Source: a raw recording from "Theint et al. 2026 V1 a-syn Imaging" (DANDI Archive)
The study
Lewy body dementias involve alpha-synuclein aggregates in cortical neurons and impaired visual perception. The authors inject primary visual cortex (V1) of Thy1-jRGECO1a mice with alpha-synuclein pre-formed fibrils, which seed aggregates, or a control solution, and image V1 over the following months.

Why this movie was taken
It is one of many recordings of spontaneous and visually evoked activity, not chosen for what it shows. The awake, head-fixed mouse faces a black screen 4 months after injection; the file does not say which injection. Two-photon imaging through a cranial window, upper layers, 200 µm deep. jRGECO1a brightens when neurons and their processes fire; it does not report aggregates. Left: fluorescence. Right: rise above each pixel's 30th percentile in this clip (dF/F), black 0% to white +73%; faint flickering grain is photon noise. Raw rate 10 Hz, 4 frames averaged, so about 0.4 s per frame; 0 to 59.6 s, an excerpt of a longer recording. Pixels 1.1 µm. Frames are rigidly aligned and smoothed; motion in depth remains and bleaching is uncorrected. No stimulus is given.

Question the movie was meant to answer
What spontaneous activity do neurons in this field show, which cells are active, when, and how strongly?

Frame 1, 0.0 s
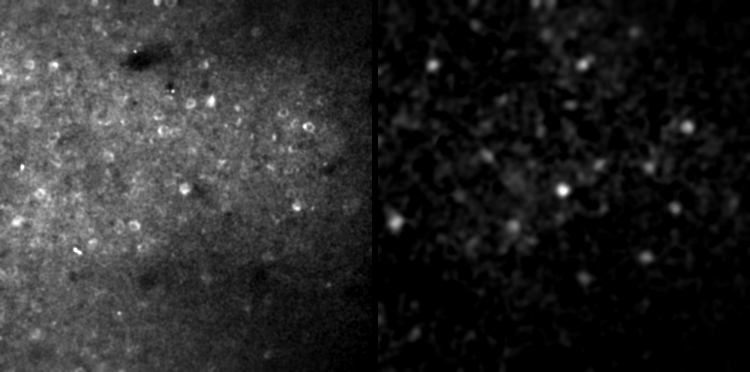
These are excitatory neurons, mostly layer 2/3 pyramidal cells at this depth in V1, embedded in neuropil, the mesh of their dendrites and incoming axons. Many somata appear as rings because jRGECO1a fills the cytoplasm but is largely kept out of the nucleus. The dark gaps are probably blood vessels, which lack the indicator and shadow the tissue below. When a neuron spikes, voltage-gated channels admit calcium, which binds jRGECO1a and brightens it; pumps and buffers then clear it. In V1 of other Thy1-jRGECO1a mice the signal halves in only 0.11 to 0.18 s (PMC6181368), so at 0.4 s per frame one brief burst can light a soma for a single frame, and longer signals need continued spiking.

With only a black screen ahead, activity should come mainly from recurrent cortical, thalamic and arousal-related input. In the study, the question is whether seeded alpha-synuclein aggregates alter such firing, but this mouse's injection is unstated and aggregates are invisible here.

The network begins in a sparse state: about a dozen scattered somata stand above their baselines, one near the centre most strongly, while most cells and the neuropil stay near baseline. Some resting-bright cells show little rise, so raw brightness alone does not mean firing. The active cells probably spiked just before or during this frame.

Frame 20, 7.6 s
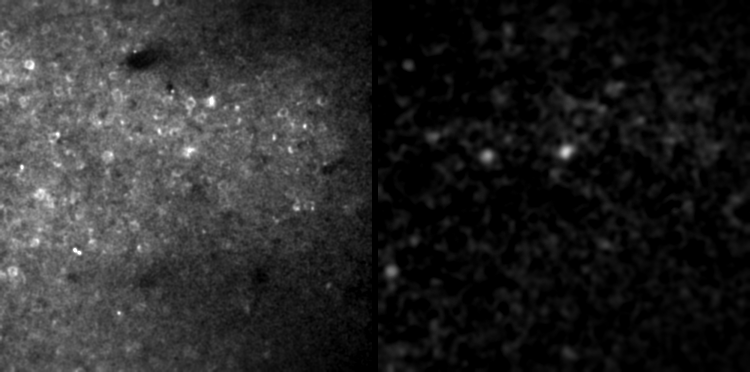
The network stays sparse, but the active group keeps changing. Most cells elevated at the start fade within 1.2 to 1.6 s, as expected once spiking stops and calcium is cleared. Different neurons then take over, with no consistent direction of spread: one right of centre at 1.6 s, one near the right edge at 2.8–3.2 s, and a right-side and a lower-left cell together at 6.0 s.

The longest activity is in one upper-left soma. It is quiet at 4.0 s, holds the top of the scale from 4.4 to 5.2 s, drops to about 30% at 6.0 s, returns to the top at 6.4 s and is nearly back to baseline at 7.6 s. The indicator decays far faster than that, so the cell probably fired two sustained bursts. The central neuron that led at the start rises again, more weakly, at 5.2 and 6.4 s, then subsides; a cell above it leads at 7.6 s.

At 2.8 and again at 5.2 s several somata and the surrounding neuropil rise together, suggesting a weak shared input, perhaps arousal-related. By 7.6 s only a few cells remain clearly active.

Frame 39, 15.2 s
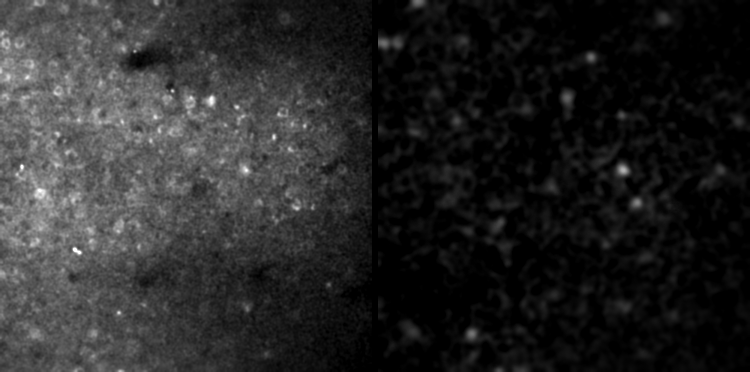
The network stays in the same sparse, rotating regime, with a handful of neurons firing at a time and the set largely replaced every second or so. The two neurons leading at 7.6 s are near baseline by 8.8 s, when about five others, scattered over the upper field, have taken over. By 15.2 s two cells right of centre are the clearest.

Some neurons return rather than firing once. The upper-left soma that gave the earlier bursts fires again at 8.0 s and then from 9.2 s, reaching the top of the scale at 9.6 s and going silent only by 11.6 s, so it probably kept spiking. The central cell that led at the start fires at 10.8 s, is at baseline by 11.6 s, and returns at 13.6–14.0 s. A right-edge cell bursts at 9.6 and 14.4 s. A lower-left cell flickers at 12.8 s, then holds about 35% from 13.6 to 14.8 s, probably through repeated spikes.

Neuropil brightens faintly and broadly at 10.0 s without recruiting many somata, which fits mostly subthreshold shared input. At 13.2 s it is at its lowest and no neuron stands out: the network falls silent for one frame before resuming.

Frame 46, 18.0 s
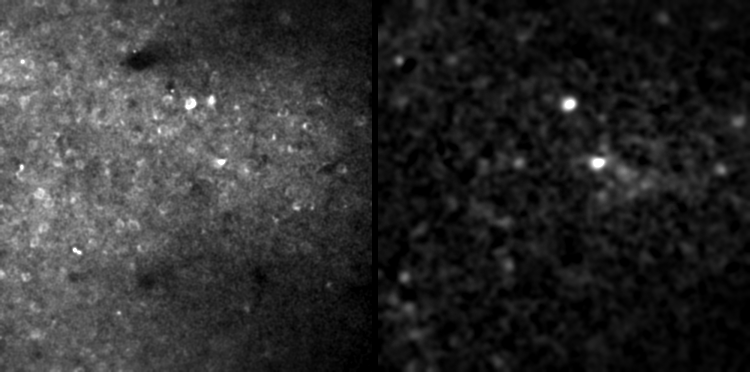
The network drops to one of its quietest moments, then shifts into a stronger, more clustered phase. At 15.6 s almost no neuron stands clearly above baseline except a top-edge soma. At 16.0 s one soma in the upper right fires almost alone, and it has mostly faded by 16.4 s, as expected for a brief burst.

Activity then builds right of centre. One cell rises weakly by 16.8 s and peaks at 17.2 s, alongside a few neighbours and faintly brighter neuropil. As it falls, the cell just below it rises at 17.6 s and reaches the top of the scale at 18.0 s. Another soma farther up jumps to the top of the scale between 17.6 and 18.0 s, probably on a burst, while its resting-bright neighbour barely changes.

This succession could reflect local recurrent excitation or shared input; the timing cannot separate them. Neuropil is also raised across the field at 18.0 s, most beside the central cell, and since the resting rings keep their positions and contrast, that glow is probably active axons and dendrites.

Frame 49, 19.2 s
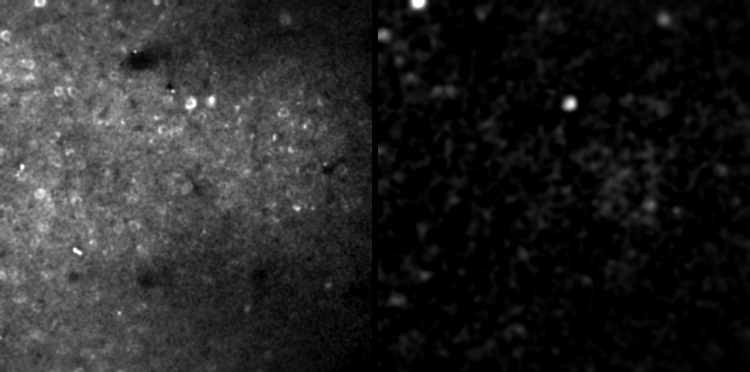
The clustered phase breaks up, and the network returns to sparse firing with a new leader. The central neuron that peaked at 18.0 s is still fairly bright at 18.4 s and close to baseline by 19.2 s, so its burst was brief. The soma farther up stays near the top of the scale through 18.8 s and is only slightly dimmer at 19.2 s. That is far too long for one transient of this fast indicator, so it probably kept spiking.

Around them, several neurons take brief, weaker turns. Just above the fading central cell, the earlier peak cell of 17.2 s returns at 18.4 s. One near the right edge holds at 18.4–18.8 s and another in the upper right rises at 18.8 s. Both are almost gone at 19.2 s, which clearance within one frame explains once spiking stops. A soma at the top edge climbs from moderate at 18.8 s to the top of the scale, probably on a burst. Faint neuropil signal lingers right of centre, perhaps residual local input.

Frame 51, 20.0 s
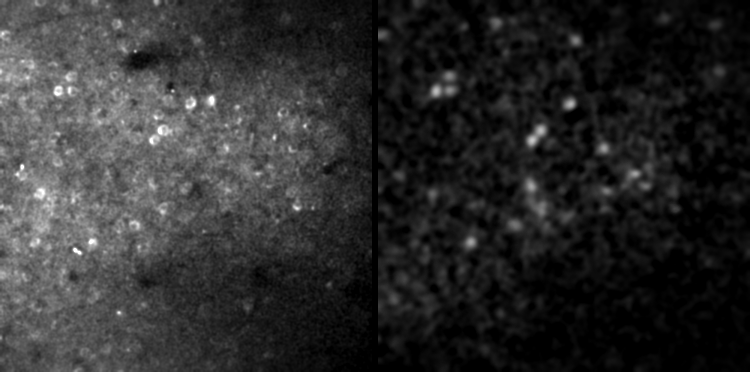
The network moves from two dominant neurons to moderate activity shared by about a dozen. The soma that has fired since 18.0 s drops at 19.6 s and then holds at about 45% through 20.0 s, so its spiking has slowed but probably not stopped. Two adjacent upper-left neurons, faintly raised at 19.2 s, brighten together by 19.6 s and are joined by a third just above them at 20.0 s. A lower-central cell peaks at 19.6 s and is already fading when a touching pair above it rises from baseline, along with several scattered cells.

Neuropil also brightens broadly at 20.0 s. Because separate cell groups rise with it while the resting rings keep their contrast, a shared input, perhaps arousal-related, is the likelier cause than a change of focus.

The top-edge soma falls from the top of the scale to about 30% within 0.4 s and is faint by 20.0 s, as this fast indicator should when a burst ends.

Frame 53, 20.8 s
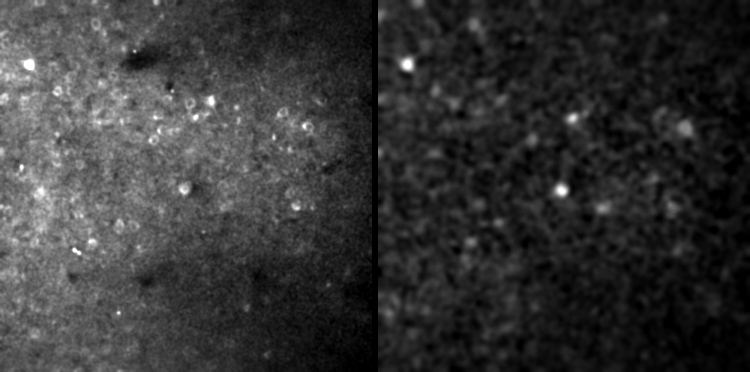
The network goes through two rapid handovers while the shared background keeps building. By 20.4 s two of the upper-left trio have faded, the third lingering, and the lower neuron of the touching central pair reaches the top of the scale while its partner barely changes, so the two are not simply sharing one signal. A left-side soma brightens too, along with neuropil at lower left.

By 20.8 s the pair is faint or at baseline, a fall that fits the indicator's fast decay. One upper-left soma, the cell that burst repeatedly up to 11 s, jumps from baseline to the top of the scale after about 9 s of silence. A central soma, already moderately raised at 20.4 s, joins it, and weaker cells rise farther right. Just below the neuron that had fired since 18.0 s, now extinguished, a different soma has risen.

Neuropil is now higher than at any earlier moment, raised by roughly a tenth across the field although few somata are strong. That suggests broad, mostly subthreshold input. The two new leaders are far apart, which argues against simple local spread and fits such common input.

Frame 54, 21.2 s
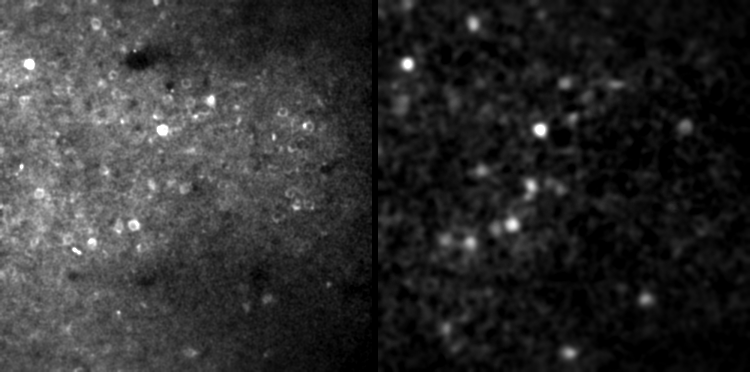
The network recruits a new, larger group of neurons while one leader holds on. The upper-left soma stays at the top of the scale across both frames, so it probably kept spiking. The central soma that had matched it drops to faint within 0.4 s, as expected when a burst ends. A cell above and to its left, the pair member that had barely changed at 20.4 s, jumps from near baseline to the top of the scale. Another below and to its left rises almost as high, both probably on bursts. Several weaker neurons around them and toward the lower left rise too, along with scattered cells near the top edge and in the lower field.

Neuropil does not rise with them: it falls by almost half from its peak 0.4 s earlier. So the somata are recruited as the broad input is already ebbing, perhaps because that input pushed them past threshold with a short delay, or because they share more specific drive. Resting rings and fixed bright spots keep their place and contrast, so these jumps are more likely firing than a change of focus.

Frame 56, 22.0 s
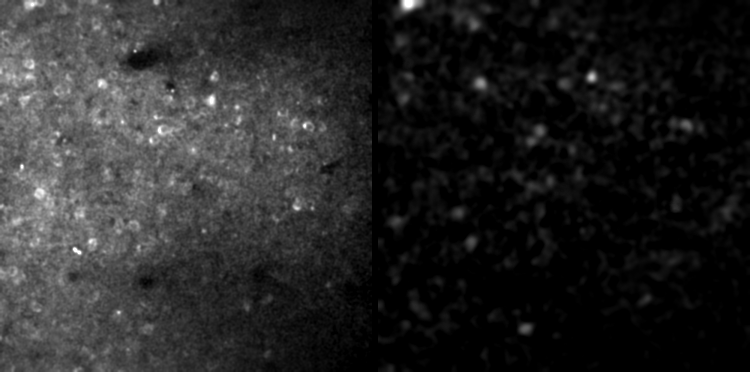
The recruited group keeps firing for one more frame, then shuts down almost together, returning the network to sparse activity. At 21.6 s the leader left of centre is still at the top of the scale and several weaker neurons below it remain raised, although neuropil has already fallen to baseline. This somatic firing therefore outlasts the broad input. Within the group, one lower-left soma brightens as its neighbour to the right dims, so their spiking is not locked together. A neuron in the right of the field and one just below the long-firing upper-left soma also rise, while that soma fades.

By 22.0 s nearly all of these are at 25% or less. Spiking probably stopped across the group, perhaps through recruited inhibition, and the indicator clears within a frame. A few scattered neurons replace them; the strongest, at the top-left border, probably burst.

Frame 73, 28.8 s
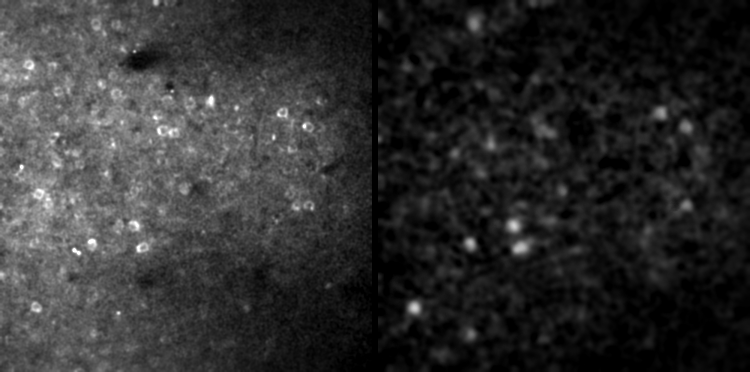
The network quietens, then rebuilds through a series of strong, mostly single-cell bursts into weaker activity shared by more cells. By 23.6 s hardly any neuron stands out, and at 24.4 s a single left-side soma does. At 25.2 s the central neuron that led at the start reaches the top of the scale together with a lower-left border cell. At 26.4 s two others do, one at left and one lower-central, probably on bursts.

Several cells return, each on its own schedule. The upper-left soma bursts at 22.8–23.2 s, is at baseline at 24.4 s and bursts again at 25.6–26.0 s. A neuron just above centre stays raised from 25.6 to 26.4 s, and its right-hand neighbour is raised at 27.6 s. The left-side and central somata both fire again at 28.4 s. The lower-central cell falls near baseline by 27.6 s, then rises more weakly at 28.8 s.

At 28.8 s that cell is joined by the soma just below it, others at lower left and at right, and faint, widespread neuropil. Shared input, perhaps arousal-related, could drive this; the resting rings hold their overall contrast, so a change of focus need not be invoked.

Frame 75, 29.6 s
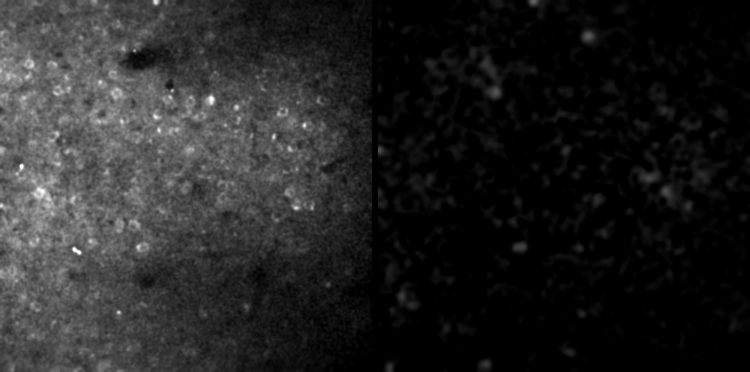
The network's widespread activity collapses within 0.8 s, probably because spiking and shared input ebb together. The cells do not stop together. By 29.2 s the upper soma of the lower-central pair and the lower-left neurons are fading, while the lower soma of the pair stays near its peak, so it probably kept spiking. A neuron to its right rises from near baseline, and two right-side cells remain raised beside faintly bright neuropil.

By 29.6 s these leaders are weak or gone, with the lower soma leaving a faint remnant, and neuropil falls across most of the field. Only a soma near the top edge and a few upper-left cells rise, weakly.

This near-silence is probably neuronal. A pair of rings left of centre dims, but those cells were raised at 28.8 s and are simply clearing their calcium; the other resting rings, the fixed bright spots and the vessel shadows look the same in both states. A few tenths of a second is ample for jRGECO1a to return to baseline once spiking stops.

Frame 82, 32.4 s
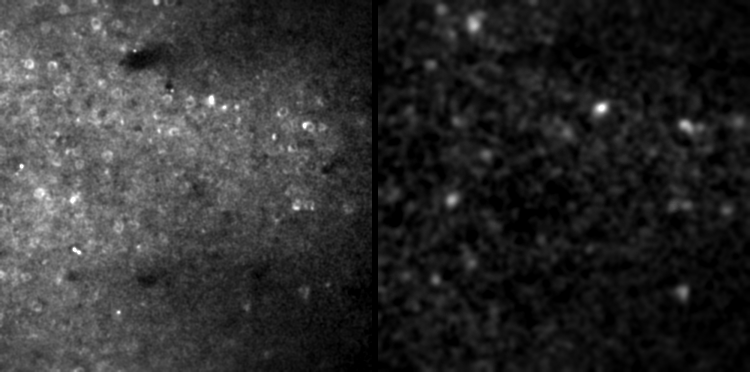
The network rebounds from its near-silence and then returns to brief turns by a few strong neurons. By 30.0 s about a dozen scattered somata and the neuropil have risen together. The resting tissue pattern is the same before and after, so shared input is the likelier cause than tissue moving back into focus.

The recurrent upper-left soma then gives the clearest sustained event. It is raised at 30.0 s, peaks at 30.4 s, dips at 30.8 s, peaks again at 31.2 s and fades stepwise to near baseline by 32.4 s. That fits two bursts with continued weaker spiking. Its neighbour, raised at 30.0 s, drops out by 30.4 s, so the two do not simply share one drive.

Two upper-right neurons jump to near or at the top of the scale at 31.6 s and are faint by 32.0 s, as expected for single brief bursts. At 32.4 s different neurons lead. An upper-central soma and one at right build from weak signals at 32.0 s, an upper-left one near the top edge has been moderately active since then, and a left-side soma rises from near baseline, probably on bursts.

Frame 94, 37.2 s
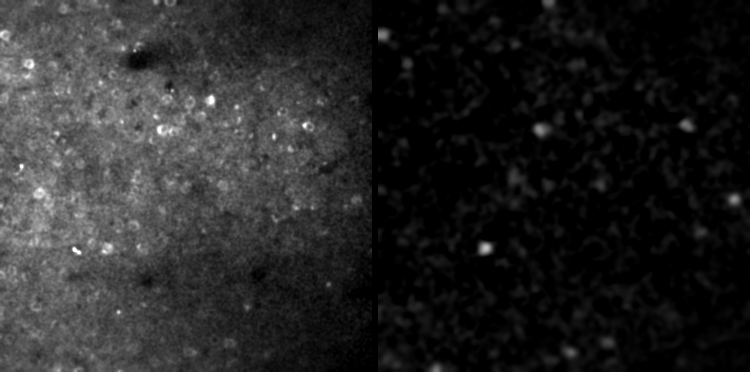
The network swings between near-silence and broader activity, then settles into sparse firing carried by a few persistent neurons. The leaders of 32.4 s give way to the recurrent upper-left soma, at the top of the scale by 32.8 s, and by 33.2 s to two upper-right ones. By 34.0 s these leave only faint remnants and few cells stand out, but the upper-left soma bursts to the top of the scale again at 34.4 s.

At 34.8 s two central somata reach or approach the top of the scale and neuropil brightens around them. The right one holds there through 35.2 s, so it probably kept spiking. By 35.6 s both are faint, and a neighbour just beside the left one is moderately active. Neuropil is now at its highest for this interval though few somata respond strongly, which suggests mostly subthreshold shared input.

By 36.4 s neuropil drops, yet a lower-left soma, an upper-central one and one at the left border are bright. The first two reach the top of the scale at 36.8 s, and all three remain raised, dimmer, at 37.2 s. The indicator decays too fast for that to be a residue, so they probably kept spiking. The right-side cell that led at 32.4 s also returns, weakly.

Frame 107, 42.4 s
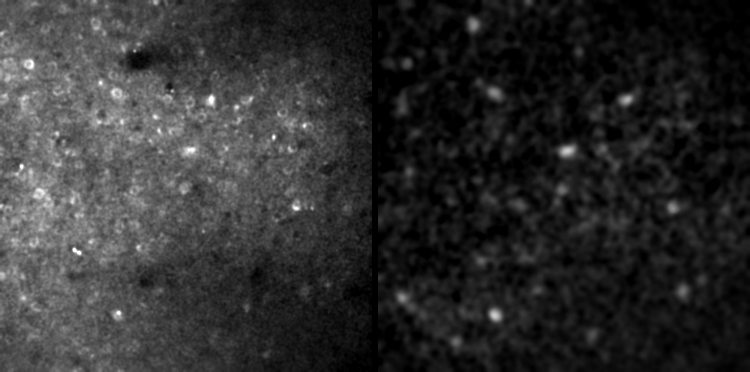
The network alternates between brief bursts in a few neurons and weak, broadly shared activity. By 38.0 s the cells that had persisted through 37.2 s are at baseline, except a dimmer right-edge one and a faint border cell, as expected once spiking stops. Neuropil rises across much of the field without recruiting many somata strongly, which fits mostly subthreshold shared input.

At 38.8 s a soma right of centre reaches the top of the scale, with several weaker cells around it, and it is still there at 39.2 s, so it probably kept spiking. It is near baseline by 40.0 s. At 40.8 s a separate cell just below it leads, paired with one farther right. At 41.2 s the first soma bursts to the top of the scale again while the right-hand cell stays raised and the cell below fades. By 41.6 s all three are faint and almost nothing stands out.

By 42.4 s a different central neuron and a lower-left one lead several scattered cells. An upper-left soma, already faintly raised at 41.6 s, strengthens, suggesting renewed spiking. Neuropil brightens too, even in the lower field that was darkest at 40.8 s, perhaps through arousal-related input.

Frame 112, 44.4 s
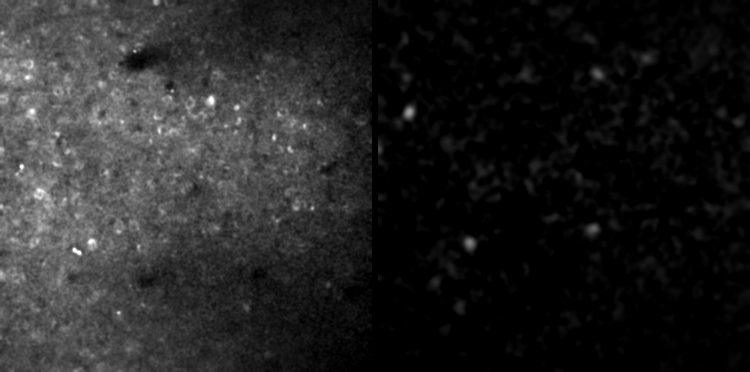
The network winds down from its broadly active state to near-silence, then a few isolated neurons fire. At 42.8 s the lower-left soma climbs to the top of the scale while the central leader and the upper-left soma fade. Its rise over two frames fits repeated spiking, and its fall to about 20% by 43.2 s fits the indicator's fast decay once spiking stops.

Weaker turns follow. A soma just below the former central leader, faintly raised at 42.4 s and quiet at 42.8 s, returns at 43.2 s, and a different cell, left of centre in the lower field, leads at 43.6 s. By 44.0 s no cell stands out strongly.

At 44.4 s an upper-left soma near the border, one at lower left and one lower-central rise moderately. The lower-left one had been weakly raised at 43.6 s, so it probably resumed spiking. Neuropil is now at its lowest for this interval, so these cells are more likely driven by their own particular inputs than by a field-wide one.

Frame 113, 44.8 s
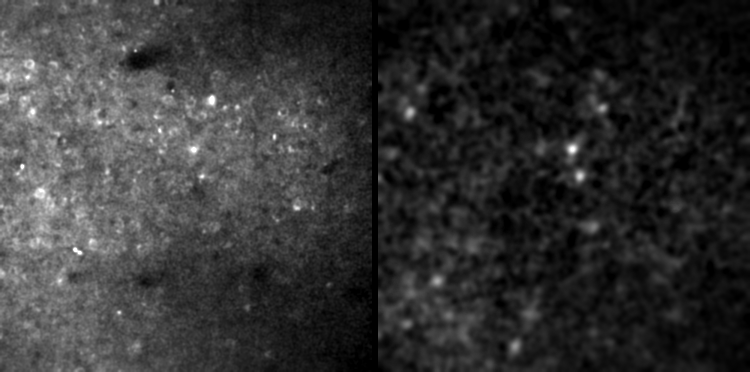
The network comes out of near-silence into a broad, mostly weak rise, with two central neurons firing strongly above it. These neighbours, one about 30 µm below the other, go from near baseline to well over 50% within 0.4 s, probably on bursts. Rising together, they may share local input or excite each other, but one frame cannot separate these.

Neuropil brightens across nearly the whole field, strongly at lower left, where a soma that was barely raised at 44.4 s strengthens. A cell near the bottom also rises. Shared input, perhaps arousal-related, could lift neuropil while leaving most somata below threshold.

Earlier leaders mostly join the rise: the upper-left border soma strengthens and the lower-central one edges up, while the lower-left soma of 44.4 s dims. The tissue moves sideways by under half a micron in this frame, too little to produce so broad a change, and the resting structures keep their overall contrast.

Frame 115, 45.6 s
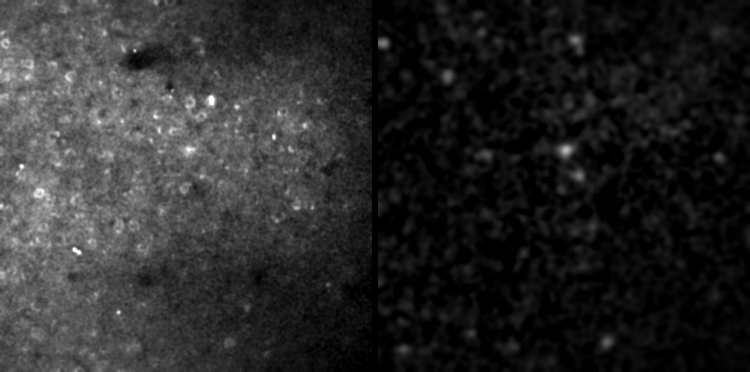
The network's broad rise subsides over 0.8 s, and the two central neurons subside with it on slightly different courses. At 45.2 s the lower one strengthens towards the top of the scale as its upper neighbour dims slightly, so both probably kept spiking but not in lockstep. By 45.6 s the lower cell is at about 30% and the upper a little brighter. They rise and end within a frame of each other, so they probably share some input, each weighting it differently.

Neuropil weakens slightly at 45.2 s and is much lower by 45.6 s, consistent with shared input ebbing. The lower-left soma that rose at 44.8 s is already faint at 45.2 s, while an upper-left soma and a second one near the bottom jump up, probably on bursts, and the first bottom cell holds.

By 45.6 s these too are faint, only one bottom cell remaining visible, as the indicator's fast decay predicts once spiking stops. A few cells near the top are weakly raised. The resting rings match their usual pattern closely in this frame, so the shutdown is probably neuronal.

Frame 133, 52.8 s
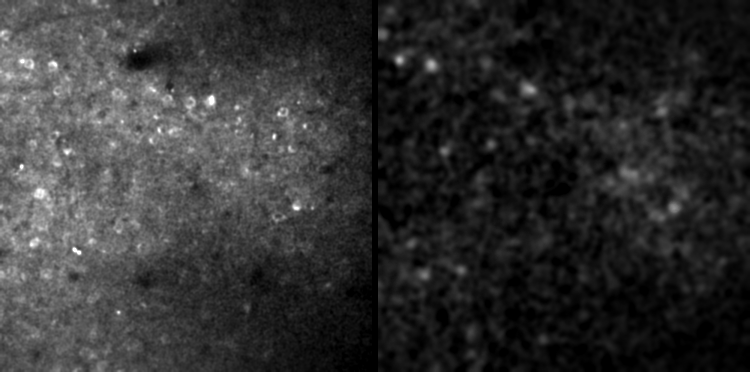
The network passes through sparse, rotating firing into near-silence, then shows a broader neuropil rise. At 46.4 s a neuron just above centre and one at right fire well above the rest, and at 46.8 s a cluster of adjacent somata just above centre is active, with one below it and two at right. By 48.0 s an upper-left pair leads. One of the pair, the soma that has burst throughout the recording, is still raised at 49.2 s with a lower-left and, weakly, a right-side neuron.

At 49.6 s that upper-left soma and another nearer the top edge reach the top of the scale together, the strongest firing of this stretch, and both fade over the next 0.8 s.

At 50.4 s neuropil is low almost everywhere while the resting rings remain visible, so shared input has probably ebbed. A lone central soma is moderately active. The different central cell seen at 46.8 s returns weakly at 51.6 s, so it fired in separate episodes.

Neuropil rises first at lower left at 51.6 s, then more widely at 52.8 s, strongest right of centre. Such regional rises suggest input reaching local groups at different times. Only a few somata respond clearly, including upper-left cells and a right-side neuron active at 48.0 s, so most input is probably subthreshold.

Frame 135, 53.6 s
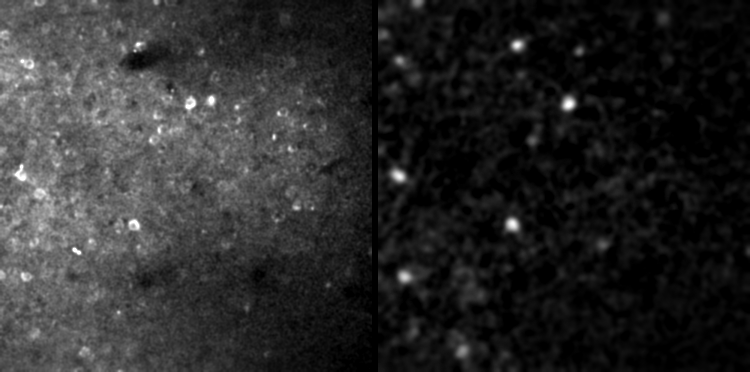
The network passes from weak, widely shared activity to low neuropil with a few strong, almost simultaneous responses. Neuropil right of centre is already fading at 53.2 s, consistent with shared input ebbing, though the right-side neuron stays raised until then. The strongest cell at 53.2 s is one at the upper-left border, faint by 53.6 s. A second upper-left soma persists through 53.2 s and dims by 53.6 s, while its partner has already dropped out.

At 53.6 s five scattered somata stand near or at the top of the scale: upper-central, beside the vessel-like shadow, left of centre, at the left border and at lower left. The lower-left and upper-central ones were faintly raised at 53.2 s; the others rise abruptly, probably on bursts. The upper-central cell is most convincing, because its ring was in view throughout and simply brightens.

Neuropil is falling as they fire, which argues against strong field-wide drive at that moment, though sparse common input could still align them. The resting rings and bright spots look unchanged, so a shift in focus is an unlikely explanation for five cells brightening at once.

